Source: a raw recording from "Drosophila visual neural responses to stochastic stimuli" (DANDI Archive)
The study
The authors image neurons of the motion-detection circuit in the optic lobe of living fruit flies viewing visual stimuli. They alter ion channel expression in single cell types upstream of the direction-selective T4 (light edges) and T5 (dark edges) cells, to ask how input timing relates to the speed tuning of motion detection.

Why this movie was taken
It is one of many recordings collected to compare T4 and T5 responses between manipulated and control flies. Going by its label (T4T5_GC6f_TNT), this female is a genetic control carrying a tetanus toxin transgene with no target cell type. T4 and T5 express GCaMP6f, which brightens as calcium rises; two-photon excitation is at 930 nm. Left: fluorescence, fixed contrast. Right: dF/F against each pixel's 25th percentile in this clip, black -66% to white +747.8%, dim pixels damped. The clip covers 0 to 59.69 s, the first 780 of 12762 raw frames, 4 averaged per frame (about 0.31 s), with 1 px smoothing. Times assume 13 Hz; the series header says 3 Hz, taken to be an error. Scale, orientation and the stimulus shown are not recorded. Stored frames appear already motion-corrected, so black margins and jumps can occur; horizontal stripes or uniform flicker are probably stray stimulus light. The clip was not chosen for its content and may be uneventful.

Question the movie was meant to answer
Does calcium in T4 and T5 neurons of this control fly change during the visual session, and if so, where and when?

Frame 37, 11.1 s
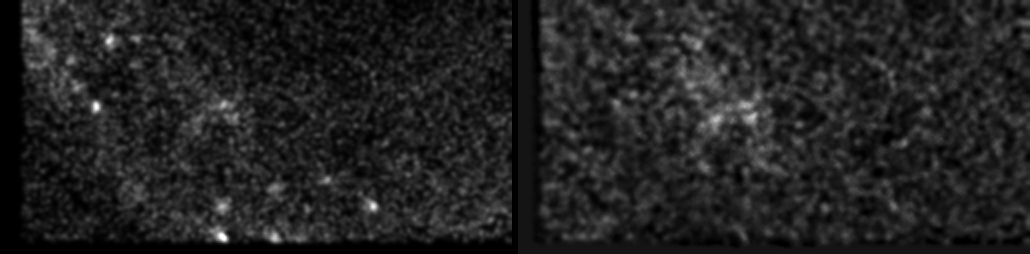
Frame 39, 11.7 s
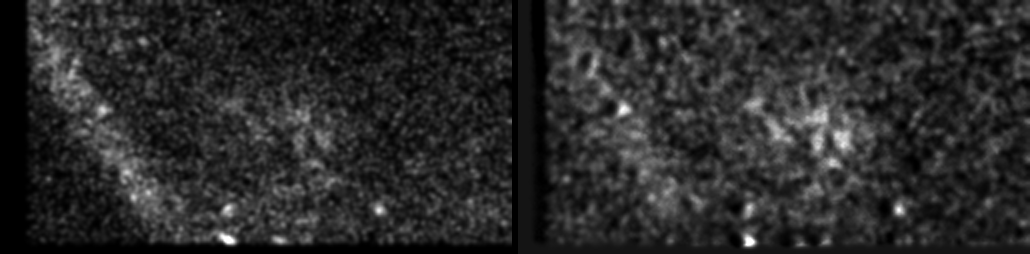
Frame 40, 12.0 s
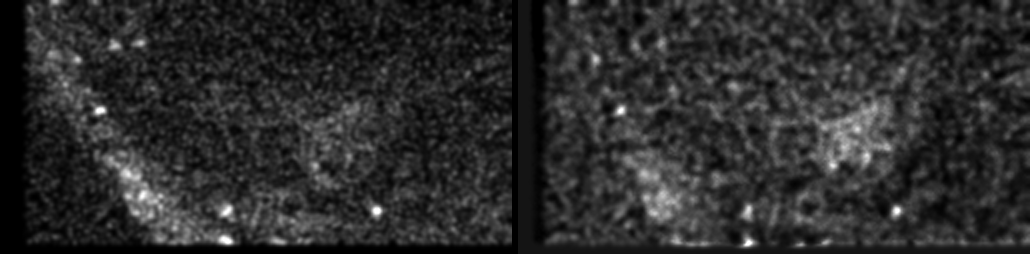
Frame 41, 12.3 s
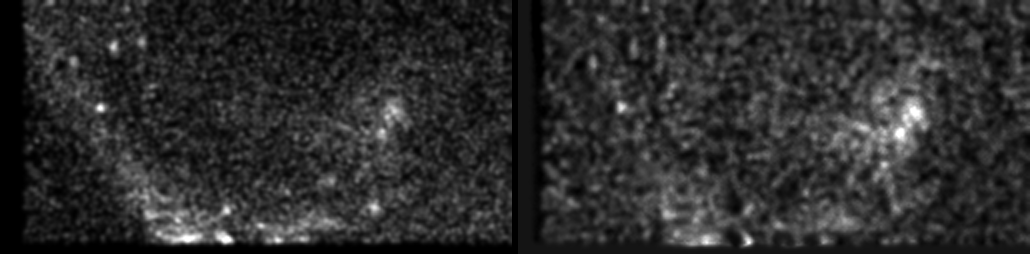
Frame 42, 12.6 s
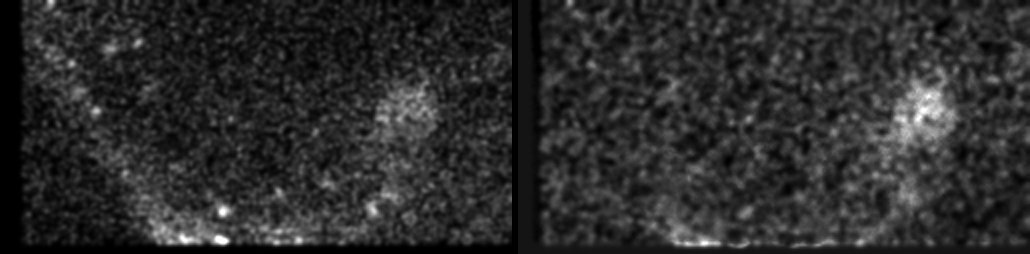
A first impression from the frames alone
Opposite sweep directions seem to light two parallel, slightly offset arcs in the inner tissue, as adjacent direction-specific layers would. Seen: at matching points along the path, activity in the inward sweeps (33.8, 34.5, 35.1, 35.4, 35.7 and 47.7 s) lies farther inside the curve than in the outward sweeps (11.1, 11.7, 12.0, 12.6, 12.9 and 25.5 s). The offset has the same sign beside the layer, mid-path and at the far end. It looks several times larger than the shift of the lower compact spots between those times. The curved layer, by contrast, lights along essentially the same strip in sweeps 1 and 3. The faint patch at 59.7 s, when outward order should return, also lies toward the outer path, which argues weakly against steady drift. Known: T4/T5 axons preferring opposite horizontal (or vertical) directions end in adjacent lobula plate layers, while dendrites of the different subtypes share medulla layer 10. Inference: the inner tissue may be lobula plate with two opponent layers in one plane, so direction selectivity would be visible here without a stimulus log. The notes describe one shared path and do not report this offset. It was judged by eye in noisy frames.

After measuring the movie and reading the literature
Opposite motion directions light separate neighbouring brain layers
In two of six flies examined, calcium waves travelling one way ran along one band of visual brain tissue and waves travelling back ran along a parallel band beside it, as the textbook layers of motion-detecting T4 and T5 cells would predict.

What cannot be tested comes first. There is no stimulus log, each combination of direction and edge type appears once, direction reverses only once, and neither scale nor layer marker is given. Layer identity is therefore inference.

The offset itself is real where the signal is strong. Four calcium waves cross the tissue: two left to right, then two right to left. On the right arm, 14 of 14 supra-threshold rightward frames peak on the outer band and 10 of 11 leftward frames on the inner one, 20-25 native pixels apart. The counts are unchanged without registration and whichever baseline is used, so registration, frame choice for the baseline and display scaling do not produce it. Four-frame averaging and smoothing blur a moving wave along its path, but cannot shift it sideways by that much. Maps of the same direction correlate at 0.66 and 0.48, opposite directions at 0.10-0.15.

The first reader's wider claim is narrowed. Mid-path the bands nearly merge, with offsets of about 1-14 pixels, and at the left end the return waves are too weak to place. The patch at 59.7 s matches no earlier wave. The outer band also responds partly to return waves.

The curved layer is a control in the two strong waves: centroids 1.1 and 1.2 px, peaks +1 and -1. In the two weak waves its peak moves from -4 to +4, so the control is loose there. Static structure correlates at 0.89-0.94 across the minute, which argues against drift, although some spots dim.

A second fly of five others shows the same separation: 8 of 8 frames against 9 of 9. It has the same order of directions, so the time confound remains. The other four movies did not group by direction; motion and unsuitable planes may be why, but they give no support.

The likeliest explanation is ordinary: T4 and T5 terminals sort by preferred direction into neighbouring lobula plate layers (PMC5582866), whereas T4 dendrites of all subtypes share one medulla layer (established knowledge). Background light suggests that waves one and three are bright edges and two and four dark edges, and each band answers both. Against a clean story, the curved layer also answers the supposed dark edges at about a third of its bright-edge strength or slightly more. I put the layer explanation at about 0.82.

Direction-specific sublayers in T4/T5 terminals were already imaged by two-photon microscopy (PMC5047565). The source paper could not be opened; its record takes direction selectivity as given. What remains is a sighting of known biology in two of six flies, with nothing new in kind.

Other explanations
1. Drift or focus change (direction is confounded with time). FOR: only one reversal; some spots dim by about 25-40%. AGAINST: spot centroids mostly within about 1 px, static correlation 0.89-0.94 and 0.83-0.91 in the second fly; the right-arm gap is about 20-25 px. The second fly shares the confound. About 0.07.
2. The two directions crossing different columns or screen positions, without direction-selective layers. FOR: stimulus unknown; layer maps for s4 correlate only 0.19-0.21 with s1 and s2. AGAINST: the layer lights on the same strip in s1 and s3 in reversed order (map correlation 0.59). About 0.07.
3. Motion locked to the stimulus. FOR: shifts of 2-4 px accompany sweeps. AGAINST: far smaller than the gap; same counts without registration. About 0.02.
4. Stray light, averaging or baseline choice. AGAINST: see a check (earlier-only and later-only baselines). About 0.02.

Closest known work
Nearest: PMC5047565 (PLoS One 2016, passages opened): two-photon GCaMP5 imaging of T4/T5 terminals; its text says up, down, front and back gratings activate specific sublayers (Fig 1C, caption only). Same: separate layers for separate directions. Differs: known grating stimulus, no travelling wave. Left as new: nothing biological; only that it can be glimpsed in these unlabelled recordings.
PMC5582866 (eLife 2017, passages opened): states, citing Maisak et al. 2013, layer 1 front-to-back, 2 back-to-front, 3 up, 4 down, with T4 for brightening and T5 for dimming. Same rule; stimulus and layer known there.
PMC5737883 (passages opened): four directionally tuned layers; T4c dendrites imaged in the medulla. Less close.
PMC6361130, PMC5997761: abstracts only; same four-layer rule.

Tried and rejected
59.7 s patch as evidence against drift: matches no sweep.
Light/dark response ratio to separate medulla from lobula plate: too similar.
First cross-movie correlations: contaminated by black margins (0.81 between opposite sweeps in rec_15982976); replaced by margin-aware registration.
Vertical alignment of right arm and of bottom layer hit or approached the search limit; perpendicular profiles used instead.
One raw ridge fit, s4 at columns 190-215, landed at y 62 on the outer side; the perpendicular profile of the same raw frames gives the inner side (+16).
The number of frames above +10 in quiet periods is about half (0.48-0.52), so a weak frame carries no side information; only supra-threshold frames were counted.

